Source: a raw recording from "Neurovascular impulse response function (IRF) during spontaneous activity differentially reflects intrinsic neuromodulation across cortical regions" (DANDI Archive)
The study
The authors use widefield imaging through cranial windows in awake, head-fixed mice to follow spontaneous neuronal calcium, a neuromodulator (norepinephrine or acetylcholine) and haemoglobin across dorsal cortex, while pupil, whisking and body movement track arousal.

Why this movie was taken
It is one of many resting-state recordings, not chosen for its content; no stimulus was given. Male Thy1-jRGECO1a mouse, implanted cannula, window over one hemisphere, anterior up (may be rotated or mirrored). Left: neuronal calcium (jRGECO1a). Middle: norepinephrine (GRAB-NE). Right: total haemoglobin (blood volume; brighter is more). Same field in each; black is outside the exposed cortex. Single cells are not resolved. Grey shows change from each pixel's clip median: calcium -5.3 to +14.3% dF/F, GRAB -3.3 to +4.2% dF/F, haemoglobin -4.0 to +9.2 uM. The clip is 54 s, 181 frames, 0.3 s apart; in the middle and right panels every second frame is interpolated. Fluorescence was corrected for haemoglobin absorption, but vessel artefacts can remain; motion and bleaching were not corrected by the clip makers. Body movement came in repeated bouts, largest at about 28-34 s; pupil was about 48-53% of eye diameter until 30 s, then mostly 54-60%. No spatial scale is recorded.

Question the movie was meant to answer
How do neuronal calcium, norepinephrine and blood volume vary over the cortex during spontaneous activity, and does the relationship between neuronal activity and blood volume depend on neuromodulation?

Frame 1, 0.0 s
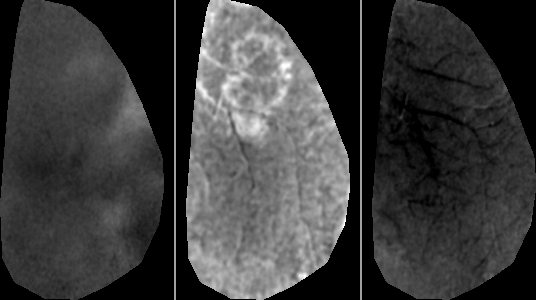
This is one hemisphere of an awake mouse's dorsal cortex, anterior toward the top and the straight edge probably the midline. Thy1 neurons, mostly excitatory pyramidal cells, carry jRGECO1a, so each pixel pools spiking and synaptic calcium from many cells and their processes. Locus coeruleus axons release norepinephrine across cortex, reported by GRAB-NE. Total haemoglobin reports blood volume. In other work, active neurons and their neighbours dilate arterioles within about a second or two, whereas norepinephrine can constrict vessels and change neuronal excitability; removing noradrenergic axons has both weakened and strengthened functional hyperaemia (PMC10923894). The recording can therefore ask whether equal neuronal activity always recruits equal blood volume, or whether arousal alters that coupling.

At the start the cortex is fairly quiet: calcium lies near its clip median, with only modest activity in lateral patches, one midway along the lateral edge and one more posterior, probably sensory areas. Blood volume is below its median, by about 3 uM in medial mid-hemisphere, so vessels there hold less blood than they typically do later. GRAB-NE sits about 1% above its median in anterior and posterior cortex but not in mid-hemisphere, where blood is lowest. That may reflect recent norepinephrine release or imperfect haemoglobin correction. Its sharp anterior rings have no calcium counterpart and probably reflect uneven expression, tissue or vessel artefact, rather than local release.

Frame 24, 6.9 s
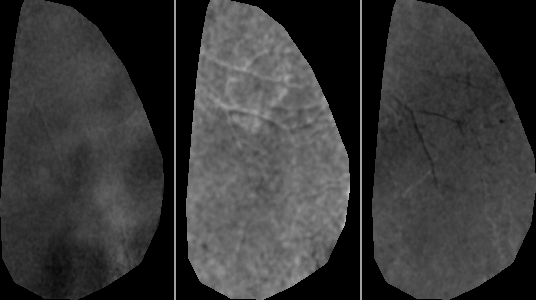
Neuronal activity moves among cortical areas as brief, regional events, while GRAB-NE settles after an early peak. Calcium is widely but weakly raised at 1.5–2.5 s, then appears in anterior and lateral patches, flares in a medial mid-hemisphere patch near 5.7 s, and now lingers only posterolaterally while posteromedial cortex falls below its median. Such shifting patches probably reflect recurrent and thalamic input to different networks.

Blood volume behaves more globally: it rises above its median by 2.4 s, dips again by 4.2 s, recovers to about its median at 6.0 s and is slipping back by 6.9 s. The first rise fits delayed arteriole dilation after the broad calcium rise. The medial flare is also followed by a recovery of about 2 uM in medial mid-hemisphere by 6.6 s, while far anterior blood hardly changes, so a local response is likely even though it only brings that region back to median.

GRAB-NE brightens to about 1.6% at 1.2 s, including mid-hemisphere, then falls to about its median, consistent with norepinephrine release and clearance, though haemoglobin and motion could contribute. Its anterior rings vanish at 2.4 s as blood rises and return by 3.6 s as blood falls, strengthening the artefact reading.

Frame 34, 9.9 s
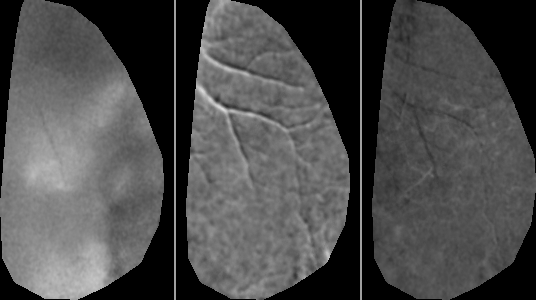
Cortical neurons quieten together, then become active across most of the hemisphere within about 1.5 s. Calcium sinks below its median by 8.4 s, deepest in lateral cortex. Activity returns by 9.0 s and concentrates in a medial mid-hemisphere patch at 9.3 s, near the earlier flare. By 9.9 s it includes posterior cortex and an anterolateral strip, while far anterior and posterolateral cortex stay lower. The sharp posterior border suggests adjoining areas with different inputs. Shared thalamocortical or arousal drive could explain the switch. Vessel outlines with paired bright and dark edges suggest brain movement, so a movement bout may be involved.

GRAB-NE shows no sustained rise comparable to the calcium rise; its vessel lines are probably motion artefact. This gives no clear evidence of a norepinephrine surge, though slow sensor kinetics could delay one.

Blood volume dips centrally at 7.5–8.4 s, then recovers to about its median without copying the calcium pattern. With a one-to-two-second vascular delay, any dilation driven by this activity may only be starting.

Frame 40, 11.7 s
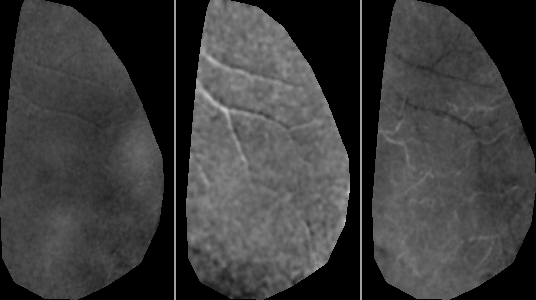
Pial arterioles now appear to dilate after the broad neuronal activation. From 10.2 s, a fine, branching vessel network gains blood across middle and posterior cortex, strongest around 10.8–11.1 s, roughly 1.5–2 s after calcium rose. Its winding branches differ from the anterior trunks, which stay low and are probably veins. By 11.7 s the sharp branches fade while surrounding tissue stays mildly raised, perhaps as arterioles relax and blood fills smaller vessels. Anterior cortex, less active at 9.9 s, gains little blood, so the match is regional but coarse.

Neuronal activity first shifts between areas: posterior cortex leads at 10.2 s, then posterolateral and medial patches at 10.5–10.8 s. It collapses to near median by 11.7 s, leaving a weak lateral patch, so the blood rise outlasts its probable drive.

GRAB-NE rises modestly in mid-hemisphere at 10.2–10.8 s, then falls by 11.4 s. Norepinephrine release is possible, but its brevity, the posterior darkening and the shifting vessel edges suggest motion or imperfect haemoglobin correction may contribute.

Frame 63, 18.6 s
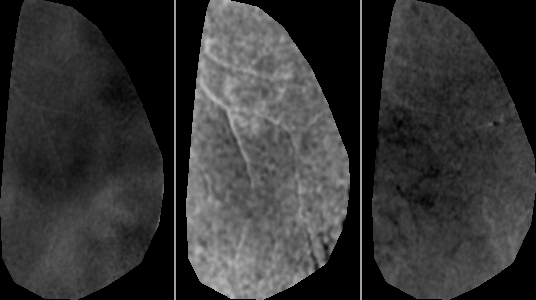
Cortex now alternates between neuronal quiet and activity every few seconds, and blood volume alternates with it. Neurons fall silent by 12.9 s, most deeply in anterolateral cortex, re-engage at 13.5–13.8 s, quieten again from 14.4 to 16.5 s except for a strip along the lateral cortex, activate at 16.8 s and are subdued at 18.6 s outside posterior cortex. The recorded body movement also swells about every 4 s, so movement, or the arousal behind it, probably sets this rhythm.

In each quiet phase, a branching vessel network in mid and posteromedial cortex loses blood, probably as pial arterioles narrow, then refills, peaking 0.6–0.9 s after neurons re-engage. The loss is not where calcium falls furthest, so local neuronal activity alone does not explain it.

GRAB-NE is raised at 13.2 s, when blood is low, and reduced at 15.0 s, when blood has recovered. At 18.6 s, however, it is raised only posteriorly and in the anterior rings and lies below median in mid-hemisphere, where blood loss is deepest; norepinephrine-driven constriction would predict the reverse. A mutant sensor that cannot respond to norepinephrine shows a similar centre-versus-margin relation to blood in another mouse, so imperfect haemoglobin correction is at least as likely. The rings brighten as local blood falls and darken as it rises, as a fixed structure of uneven expression would.

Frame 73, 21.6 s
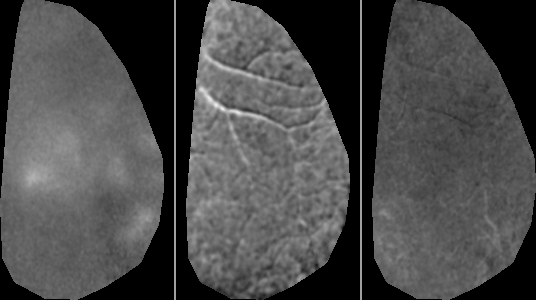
Cortical neurons come out of another quiet phase area by area, then re-engage across the hemisphere. Calcium rises along a lateral strip at 19.2 s, narrows to one lateral patch at 19.5 s, then shifts to medial mid-hemisphere and posterior patches by 20.1 s. After a near-median pause, it is broadly raised at 21.6 s, with the medial site flaring again alongside posterolateral cortex. Body movement swells again at 20–22 s, so movement or arousal probably contributes.

The branching vessel network in mid and posteromedial cortex empties most deeply at 19.2–19.5 s, refills by 20.7 s and peaks at 21.0 s, before the broad calcium rise. Neurons active at 19.8–20.4 s may have driven this dilation, about 0.9 s later, though it is wider than their patches.

GRAB-NE opposes blood volume in posterior cortex, about +0.8% at 19.2 s and −1.5% at 21.0 s. In mid-hemisphere, where blood loss is deepest, it lies about 1% below median at 19.2–19.5 s and recovers as blood returns. Norepinephrine constricting arterioles would make GRAB-NE highest where vessels narrow most, so this pattern gives that idea little support; a haemoglobin correction that errs in opposite directions in different regions could explain both signs.

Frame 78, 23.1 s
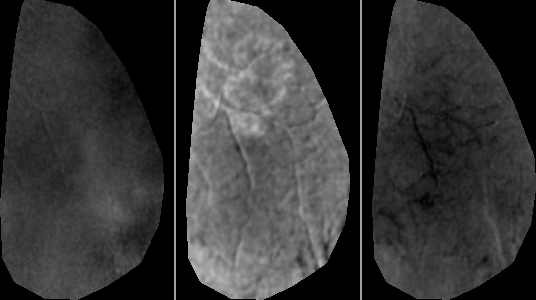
The cortex drops into another quiet phase, and this time blood volume falls when the preceding activity should have raised it. Calcium leaves the medial site for an anterolateral band and a mid-lateral patch at 21.9 s, falls to near median by 22.2 s, flares briefly in posterolateral cortex at 22.5 s, and by 23.1 s is well below median, deepest along the lateral edge. This looks like activity handed between networks before shared drive is withdrawn.

Blood has been draining from the 21.0 s peak without a pause, and the branching vessels in mid-hemisphere are clearly depleted by 23.1 s, probably as pial arterioles narrow. Activity at 21.6–21.9 s was as strong as in other cycles that brought a blood gain, so coupling appears variable. Vessels already relaxing from the previous dilation, or a movement-linked vascular rhythm, could mask a small response.

GRAB-NE rises only about half a percent over the same second, in anterior and posterior cortex, and stays below median where blood loss is deepest. Norepinephrine-driven constriction could override dilation, but so small a change in the wrong place gives it little support, and residual haemoglobin artefact is possible.

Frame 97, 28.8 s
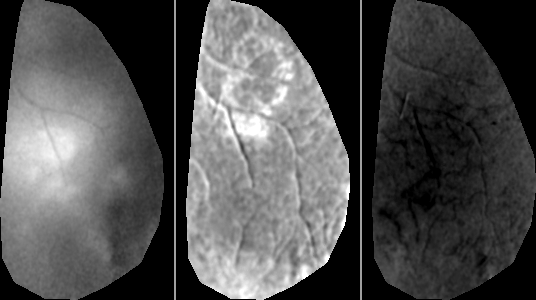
The cortex completes further quiet-active cycles, then enters its strongest activation so far as the largest movement bout begins. At 24.0 s calcium is deeply low outside a mid-lateral band. By 24.9 s neurons are active in several medial and lateral patches, then activity narrows to the lateral edge at 25.8 s. A second broad activation follows at 26.7 s, strongest in medial mid-hemisphere, and fades by way of a posterolateral patch at 27.0 s. After a deep, mainly posterior silence at 27.9 s, medial mid-hemisphere neurons surge to about 10% by 28.8 s, while posterolateral cortex stays low. Movement-related input to trunk or limb sensorimotor cortex is a likely driver.

The branching arterioles refill by 25.8 s, about 0.9 s after the first activation, but mid-hemisphere then loses blood through and after the second one and is deeply depleted at 28.2–28.8 s. As at 21.6 s, the second of two closely spaced activations brings no blood gain. The medial surge coincides with low blood; its own dilation has not had time to develop.

GRAB-NE is low at 25.8 s and, between 28.2 and 28.8 s, jumps by about 2% everywhere, including blood-depleted mid-hemisphere. That breadth fits arousal-linked norepinephrine release, but movement and the anterior rings, which brighten whenever blood is low, show that artefact contributes.

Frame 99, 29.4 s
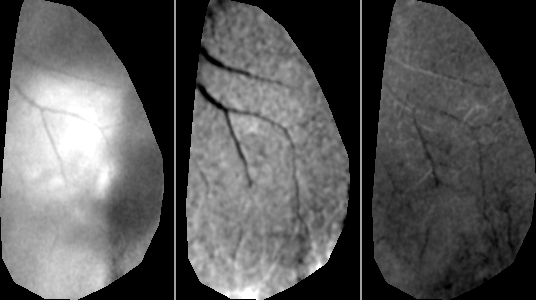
Movement-associated activity spreads from the medial mid-hemisphere site across much of sensorimotor cortex within 0.6 s. Calcium extends forward and laterally by 29.1 s, with a separate small medial focus and a lateral strip, then merges into one intense territory by 29.4 s. Abrupt anterior and lateral borders, with posterolateral cortex still low, suggest areas with different inputs; limb and trunk feedback plus motor drive probably recruit this territory. Posterior cortex also becomes strongly active, perhaps through arousal.

The emptied mid-hemisphere vessels refill toward median, and fine branches brighten anterolaterally, probably as arterioles begin dilating; posterolateral vessels stay low. This may be the onset of coupling to the surge, but a large rise has not yet developed.

GRAB-NE falls to near median anteriorly yet remains raised in mid-hemisphere and, most of all, in the still blood-depleted posterior cortex. Its rings fade just as blood refills there, and the anterior trunks turn sharply dark, so absorption by blood and brain motion both shape this signal.

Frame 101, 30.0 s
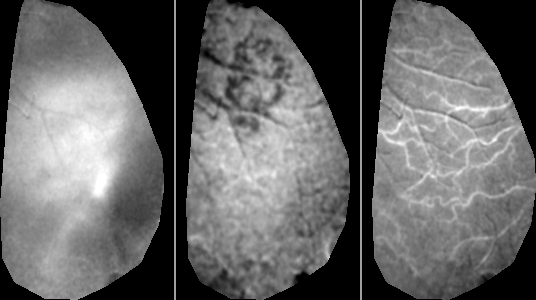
Pial arterioles now dilate strongly, the large vascular response that was missing at 29.4 s. By 30.0 s winding, interconnected branches fill with blood from the lateral to the medial edge, about 1.2 s after the medial neuronal surge, while the tissue between them gains less. This fits arterioles relaxing before the smaller vessels fill. The brightest branches serve the active mid-hemisphere, but others brighten in anterior and posterolateral cortex, where calcium is low. Dilation probably spreads upstream through the vessel wall, or arousal adds a global drive.

Neurons keep firing: the sensorimotor territory stays within about 15% of its peak, with a bright focus at its posterolateral corner and a weak band running posteromedially from it.

GRAB-NE falls anteriorly, with the rings now dark, and at the posterior edge, but in mid-hemisphere it climbs from about 1 to 2% as blood rises by about 5 uM. There, vessels dilate while the sensor signal rises, so either strong local drive outweighs any constriction or the haemoglobin correction overshoots. The arterioles do not appear as matching dark lines in GRAB-NE, which argues against simple under-correction in mid-hemisphere, though motion still complicates it.

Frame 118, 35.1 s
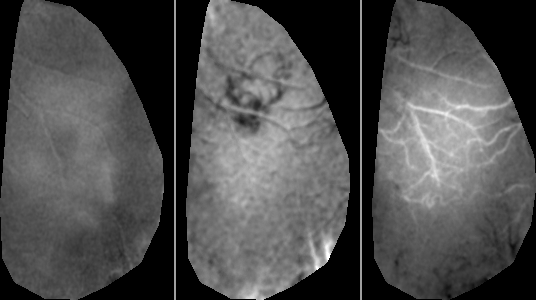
Sustained sensorimotor activity drives the largest blood-volume response so far. Neurons across the territory stay active until 34.5–34.8 s. Their peak moves anterolaterally at 30.3 s, to an intense medial focus at 30.6 s, to the posterior part at 32.4 s, and across the whole territory again in a last surge at 34.5 s, probably as movement feedback recruits different body-part maps. Calcium then falls steeply and is only mildly raised at 35.1 s.

The winding arterioles stand out most at 30.6–31.2 s and then fade relative to tissue, while total blood keeps rising to about 31.8 s. The straighter trunks peak later, at 31.8–33.0 s, and remain nearly full at 35.1 s, supporting their identity as veins receiving the extra inflow. Vessels at the anteromedial and posterior margins instead lose blood. In other work large draining veins lose blood early in locomotion (PMC11931294), so these may be veins giving up volume; constriction outside the active territory is an alternative.

GRAB-NE is raised by 1–2.7% in mid-hemisphere, where blood gain is greatest, and falls below median anteriorly and posteriorly. Norepinephrine therefore does not visibly prevent strong dilation there, although haemoglobin over-correction could mimic this. Bright posterolateral streaks beside blood-depleted vessels probably reflect artefact.

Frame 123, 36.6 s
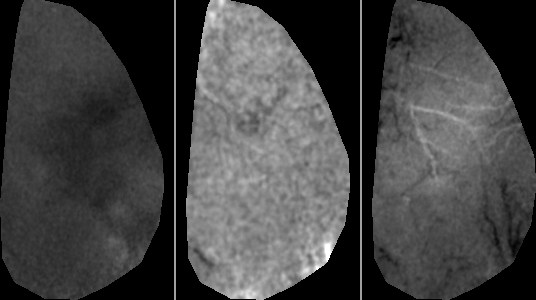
Neurons withdraw the drive behind the large blood response, and the vessels follow within about a second. Sensorimotor calcium, still mildly raised at 35.1 s, reaches its median by 35.7 s. By 36.6 s it is below median, lowest in the anterolateral and medial mid-hemisphere cortex that had been active, perhaps from reduced input or inhibition after sustained firing. Only a weak posterolateral flare interrupts this at 35.7 s.

Winding arterioles fade between 35.4 and 36.6 s as mid-hemisphere tissue returns toward median, while the straighter trunks empty more slowly, as expected of draining veins. Posterolateral and medial-edge vessels lose more blood.

The mid-hemisphere GRAB-NE rise fades with the blood gain by 36.0 s, strengthening the over-correction explanation. A more uniform rise by 36.6 s may be norepinephrine release, but blood began falling beforehand, so it could reinforce constriction without having started it.

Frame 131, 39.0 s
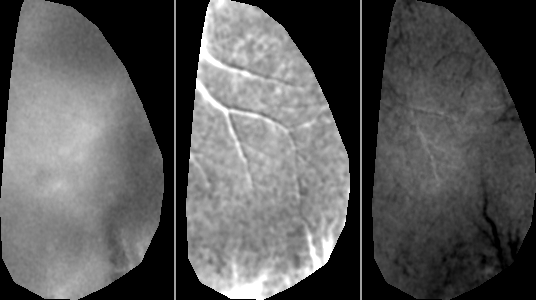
Neurons re-engage in weak steps, then activate abruptly across much of the hemisphere. From the silence at 36.6 s, medial neurons stir by 36.9 s; by 37.2 s calcium is broadly raised across sensorimotor cortex with a separate posterolateral focus, fades to those sites at 37.5 s, recurs at both with a lateral focus at 38.1 s, subsides by 38.7 s, then jumps at 39.0 s, leaving anterior and lateral cortex lower. Shifting vessel edges show brain motion, and a movement bout is recorded, so movement or arousal probably supplies this drive.

The 37.2 s activation adds only about half a micromolar to sensorimotor blood. Posterior cortex refills to median by 37.8 s, then empties again by 39.0 s along with the posterolateral vessels, about 1–2 s after neurons there fired, when dilation might be expected. The venous trunks continue draining.

GRAB-NE eases by 38.4 s and rises by nearly 2% everywhere by 39.0 s, including mid-hemisphere, where blood is still above median. Arousal-linked norepinephrine could be constricting vessels against the local drive, but GRAB-NE is brightest at the blood-depleted posterior margins and along displaced vessels, so artefact clearly contributes. The latest surge is too recent to judge its vascular response.

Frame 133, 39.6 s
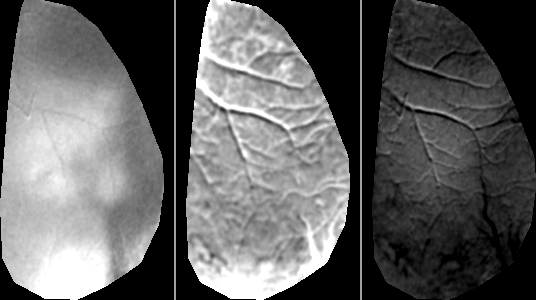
Movement- or arousal-linked activity, already strong in sensorimotor cortex, flares in posterior cortex within about 0.3 s. Neurons intensify first in one mid-hemisphere territory at 39.3 s. By 39.6 s that territory is still at its peak but has divided into medial and lateral foci along its posterior side, while a posterior area, probably visual cortex, jumps from about 5 to 14% with an abrupt lateral border. That border suggests a distinct input, perhaps thalamocortical drive or signals about self-motion. Blood volume at the posterior site falls by less than 1 uM from 39.0 to 39.6 s, too little to explain so large a jump; nor can edge-like brain motion, because the patch is broad and smooth.

Posterior vessels empty further beneath these active neurons, and it is too early to expect dilation. The sharpened vessel edges across blood volume and GRAB-NE indicate brain displacement rather than new dilation. GRAB-NE stays raised, especially posteriorly, but was already bright there before the flare. Norepinephrine might have primed these neurons, though low blood and motion leave artefact equally plausible.

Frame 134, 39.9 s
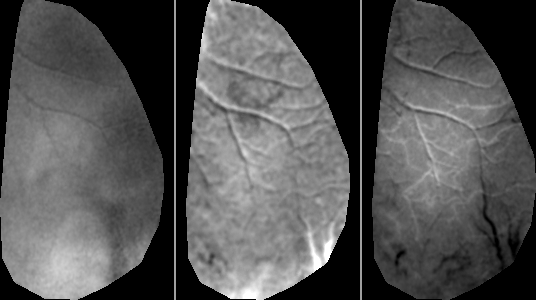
Sensorimotor neurons cut back their firing just as the vascular response to it is due. Calcium across sensorimotor cortex falls by about half of its excursion in 0.3 s, and its medial and lateral foci almost vanish. This is at least as fast as jRGECO1a usually decays, with a half-decay of about 0.39 s in mouse visual cortex (PMC4846379), so shared drive probably stopped almost at once. Posterior neurons also quieten but remain the most active, within a rounded territory that keeps its sharp lateral border.

Fine winding branches appear filled on both sides of the central trunk, and posterior vessels still look depleted. Blood volume at this moment is interpolated between its neighbours, however, so dilation may begin at any time after 39.6 s, or 0.6 s or more after the abrupt calcium rise at 39.0 s. Posterior neurons flared only 0.3 s ago, so this is no evidence of failed coupling there.

GRAB-NE appears lower as blood appears higher, so easing norepinephrine might permit the dilation, but this too is interpolated and cannot show which changed first. Motion or imperfect haemoglobin correction likely contributes, and the bright streaks beside depleted posterolateral vessels persist.

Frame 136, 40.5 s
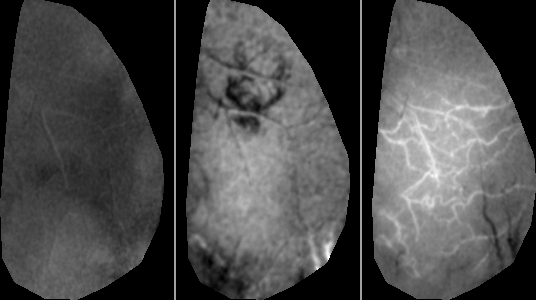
Pial arterioles now dilate across mid-hemisphere and into posterior cortex, while the neurons that probably drove them are already quiet. By 40.2 s winding branches fill sharply, about 1.2 s after the abrupt sensorimotor calcium rise, and tissue between them gains blood too, by more than 5 uM in 0.6 s. Posterior cortex gains about 3 uM over the same 0.6 s after its own flare, and its branches are now clear. Coupling there was therefore intact, despite raised GRAB-NE beforehand.

Calcium falls below median over much of sensorimotor cortex; the posterior territory fades more slowly, leaving a weak rounded remnant.

A bright arteriole crosses the straight posterolateral vessels, which stay depleted. These are probably veins not yet reached by the extra inflow, which fits better than arousal-linked constriction around a dilated arteriole.

GRAB-NE drops in the anterior rings and posterior margin but stays raised mid-hemisphere, where blood gain is greatest. Falling norepinephrine could permit dilation, but that overlap again suggests haemoglobin over-correction, and interpolation blurs which changed first.

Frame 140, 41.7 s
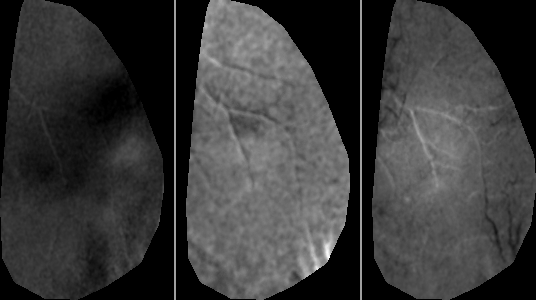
Pial arterioles relax back toward resting calibre within about 0.6 s, roughly 1.2 s after neurons cut their firing at 39.9 s. The fall in drive thus has a delay similar to the rise. Winding branches stay full until 40.8 s, fade by 41.1 s and have mostly vanished by 41.4 s, while the straight central trunk remains full, as a draining vein would. The lateral trunk is now filled anteriorly but depleted posteriorly, probably because mid-hemisphere tributaries join downstream; this supports its being a vein.

Neuronal silence deepens, especially in anterolateral cortex. Only a small posterolateral focus flares at 41.1 s, followed by a weaker mid-lateral one at 41.7 s, suggesting local input persists without shared drive.

GRAB-NE recovers anteriorly and posteriorly while its mid-hemisphere excess fades with blood volume. Norepinephrine release could hasten constriction, but this repeats the 36 s pattern, so haemoglobin over-correction remains likely mid-hemisphere, and falling drive alone could explain the vessels.

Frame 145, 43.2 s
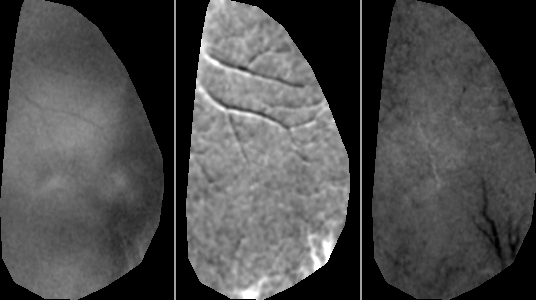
Shared drive returns abruptly to sensorimotor cortex after a second in which only local networks fired. Until 42.6 s medial and mid-hemisphere neurons stay silent while small lateral foci take turns, mid-lateral at 41.7 s, farther back at 42.0 s, then both at 42.3 s. At 42.9 s calcium jumps across medial cortex with a small, intense focus at the posterior end of the central trunk; by 43.2 s activity extends forward and laterally, with a second focus at the posterolateral corner. The lateral edge now lags, so the two regions probably receive different inputs. Displaced vessel edges sharpen with the surge, suggesting movement accompanies it.

The central trunk empties and posterolateral veins lose more blood by 43.2 s, as expected while inflow is still low after the quiet phase. Dilation from this surge is not yet due.

GRAB-NE rises broadly by 43.2 s as neurons re-engage, so norepinephrine may accompany arousal; but blood was already falling, and motion exaggerates the vessel edges.

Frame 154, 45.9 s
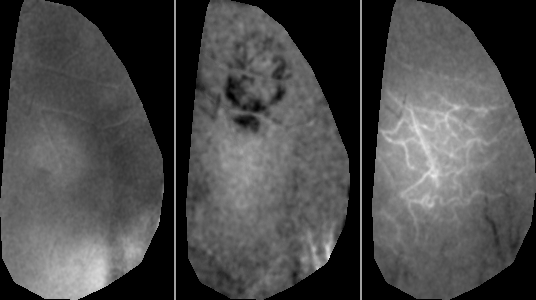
Successive activations add to one another here: weaker drive partly dilates mid-hemisphere arterioles, and a stronger surge dilates them further. Fine branches around the posterior end of the central trunk fill by 43.8 s, within about 0.9 s of the earlier activation. Blood there keeps rising to 44.4 s and holds through 45.0 s, while neurons fire first in small shifting foci and then more strongly. Sensorimotor calcium climbs from 44.1 s to a plateau at 44.7–45.3 s, and the whole winding network fills by 45.6 s, about 0.9 s after the plateau begins, on top of the blood already gained.

By 45.9 s sensorimotor firing has mostly faded and posterior cortex flares within its sharp lateral border, repeating the sequence near 39.6 s. This suggests a recurring handover or shared drive reaching it later. Its vessels have not yet dilated.

The central trunk was already full before 45.6 s and gains little more with the arterioles, as expected of a slowly draining vein.

GRAB-NE drops anteriorly and posteriorly by 45.6 s but stays raised where blood gain is greatest. Falling norepinephrine could permit dilation, but haemoglobin over-correction still probably explains the mid-hemisphere excess.

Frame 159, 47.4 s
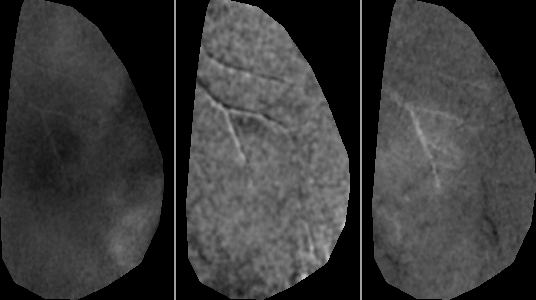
Shared drive is withdrawn again, and the arterioles relax within about a second. Posterior neurons wind down from 45.9 s and are near or below median by 47.1 s, while sensorimotor cortex falls into a deep silence around the central trunk. Only small lateral groups fire in turn, anterolateral at 46.8 s, mid-lateral at 47.1 s and posterolateral by 47.4 s, again suggesting local inputs that outlast shared drive.

The winding arterioles are full at 46.2 s and largely gone by 46.8 s, while the central trunk stays filled, again like a draining vein. Posterior cortex gains almost no blood in the 1.5 s after its flare, although calcium reached about 7%. The 39.6 s flare, about twice as strong, was followed by a gain of nearly 5 uM, but from emptied vessels, so coupling differs far more than the neuronal events do.

GRAB-NE is nearly uniform at 46.8 s, as its anterior and posterior dips recover, and falls to about its median by 47.4 s, when the mid-hemisphere excess has gone with the blood. Norepinephrine might suppress the posterior response, but posterior GRAB-NE was about 1% below median at the flare. A weaker flare or a higher starting volume explains it more simply, and reversing vessel edges show brain motion.

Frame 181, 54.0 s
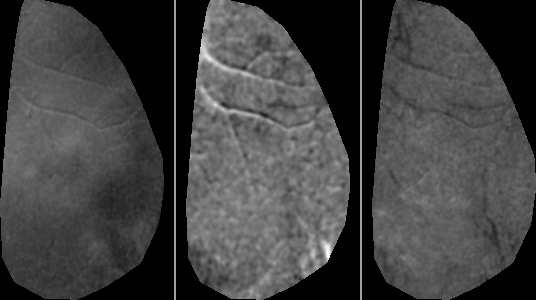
Cortex runs two more quick cycles of drive and vascular response. Medial mid-hemisphere and posterolateral neurons activate briefly at 48.0 s, fall quiet by 48.6–48.9 s, then medial, mid-hemisphere and posterior neurons activate together by 49.5 s. By 50.7 s only posterolateral cortex remains active. Silence deepens to 52.5–52.8 s, sparing a lateral band; mid-hemisphere neurons flicker at 53.1 s and re-engage at 54.0 s.

Blood rises slightly by 48.6 s, then fine arterioles are depleted at 49.5 s, while the central trunk remains full, again like a slower-draining vein. Branches and tissue refill to a peak at 50.4 s, about 0.9 s after activation, including posterior cortex, which gains about 2.6 uM from an emptied state. The winding network then empties deeply by 52.2 s, as expected when arterioles narrow after drive stops. It has returned near median by 54.0 s, with a few mid-hemisphere branches filling.

GRAB-NE again opposes blood volume posteriorly, high at 49.2 and 52.2 s and low at 51.0 s, but its mid-hemisphere signal is high at the 50.4 s blood peak and low at the 52.2 s trough. Norepinephrine may reinforce constriction, yet neuronal drive alone could explain this cycle, and imperfect haemoglobin correction leaves its role unresolved.

